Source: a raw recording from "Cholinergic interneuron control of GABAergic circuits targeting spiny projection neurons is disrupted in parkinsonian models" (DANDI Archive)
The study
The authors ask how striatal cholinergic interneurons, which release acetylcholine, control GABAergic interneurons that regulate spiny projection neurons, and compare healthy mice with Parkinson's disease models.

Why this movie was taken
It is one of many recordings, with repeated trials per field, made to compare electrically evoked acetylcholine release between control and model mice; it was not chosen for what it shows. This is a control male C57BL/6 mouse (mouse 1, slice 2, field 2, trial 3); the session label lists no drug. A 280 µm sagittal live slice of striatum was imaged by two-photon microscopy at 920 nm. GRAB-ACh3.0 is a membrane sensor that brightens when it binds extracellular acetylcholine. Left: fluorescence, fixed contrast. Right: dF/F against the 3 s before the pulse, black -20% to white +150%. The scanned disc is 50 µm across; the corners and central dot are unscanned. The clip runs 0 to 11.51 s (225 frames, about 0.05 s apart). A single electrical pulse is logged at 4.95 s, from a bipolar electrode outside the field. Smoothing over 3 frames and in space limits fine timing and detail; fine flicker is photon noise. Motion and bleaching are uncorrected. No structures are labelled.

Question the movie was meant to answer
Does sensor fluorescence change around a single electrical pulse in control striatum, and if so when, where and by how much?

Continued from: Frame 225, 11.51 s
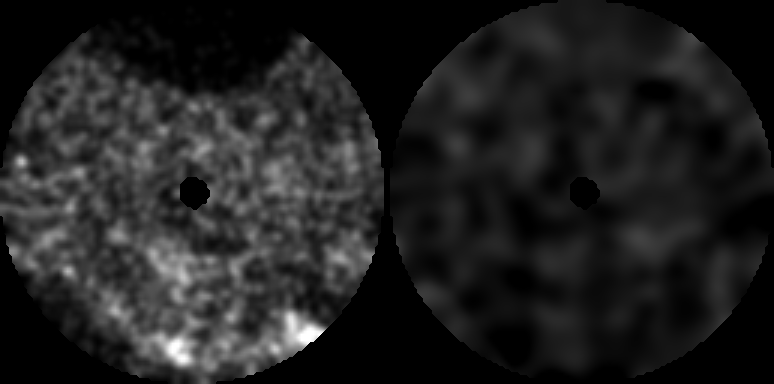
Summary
Cholinergic axons release acetylcholine from scattered varicosities in striatal neuropil, where acetylcholinesterase and diffusion normally remove it quickly. GRAB-ACh3.0 reports what reaches sensor-bearing membranes. From 0 to about 4.83 s the tissue rested: weak patches came and went, and no synchronous transient appeared, although steady or unsynchronised release could be hidden in the baseline. The sensor dimmed slowly throughout, from about 8% above its reference at the start to 2% below just before the pulse and 5% below at the end, most likely by bleaching. Around the 4.95 s pulse, acetylcholine rose across the field. The first rise, at 4.93 s, probably reflects frame timing and smoothing, and the centre led the margin as it does in other control fields of this study, so scan order is likelier than a travelling wave. The signal peaked at about 5.04 s, roughly 25% above its level just before the pulse, then fell to about 18% by 5.19 s, 11% by 5.29 s and 5% by 5.55 s, and was back at the pre-pulse level by 5.96-6.01 s. No rebound or lasting dip beyond the slow dimming followed through 11.51 s. A brief, nearly synchronous release followed by rapid clearance explains this best.

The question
Yes: sensor fluorescence increases after a single pulse in this control slice. The rise begins around 4.95 s, peaks about 0.09 s after the pulse, halves about 0.23 s after the peak and is gone about 1 s after the pulse. Average neuropil gains about 25% over its pre-pulse level, well beyond its frame-to-frame noise of about 1%. The response covers the neuropil, while the unlit region's interior stays near baseline. It is uneven: one side of the field stayed 7-13 points above the rest from 4.93 to 5.24 s, and the bright band with the clumps gained least in percentage terms, partly because its resting fluorescence is high. Small patches are too unstable to call hotspots. Smoothing blurs the exact onset and peak. Three other control recordings, from two fields, reached nearly 60%, so this single trial represents neither control variability nor any difference from Parkinson's-model mice.

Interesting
1. A thin rim beside the unlit region appeared after the main rise, held near 30% at 5.09-5.19 s and outlasted the neighbouring neuropil until about 5.5 s. The image moved by roughly 0.1 µm toward the unlit region after the pulse, but a shift of that size would explain only part of it. It could be responding membrane bordering a cell, vessel or fibre bundle, reached by acetylcholine slightly later, or a larger local movement. Confidence is low. Motion correction, repeated-trial averaging and a structural label would test this.

2. The fade halved about every 0.23 s, faster than the 0.9 s or more reported for this sensor in other slices (PMC9363114), yet two recordings from another control mouse in this study halved in 0.12-0.14 s. If the sensor behaves alike in both, its unbinding does not set the pace here, and clearance or the end of release is slower in this field. Confidence is moderate for the times, low for the cause. In other striatal slices, acetylcholinesterase inhibition prolongs the signal (PMC13449880); repeating that here, at matched temperature, would show how much hydrolysis limits it.

3. No synchronous rebound or lasting dip followed the pulse, despite known GABAergic (PMC7547109) and dopaminergic (PMC6175576) feedback onto cholinergic interneurons. Feedback may be weak here, or tonic acetylcholine may contribute too little to reveal it above the slow dimming. Confidence is moderate that no large field-wide change occurred, low about the cause. Cell-attached recordings, with nicotinic, GABA-A or D2 blockers, could separate these, while a muscarinic antagonist on the sensor would reveal tonic acetylcholine.

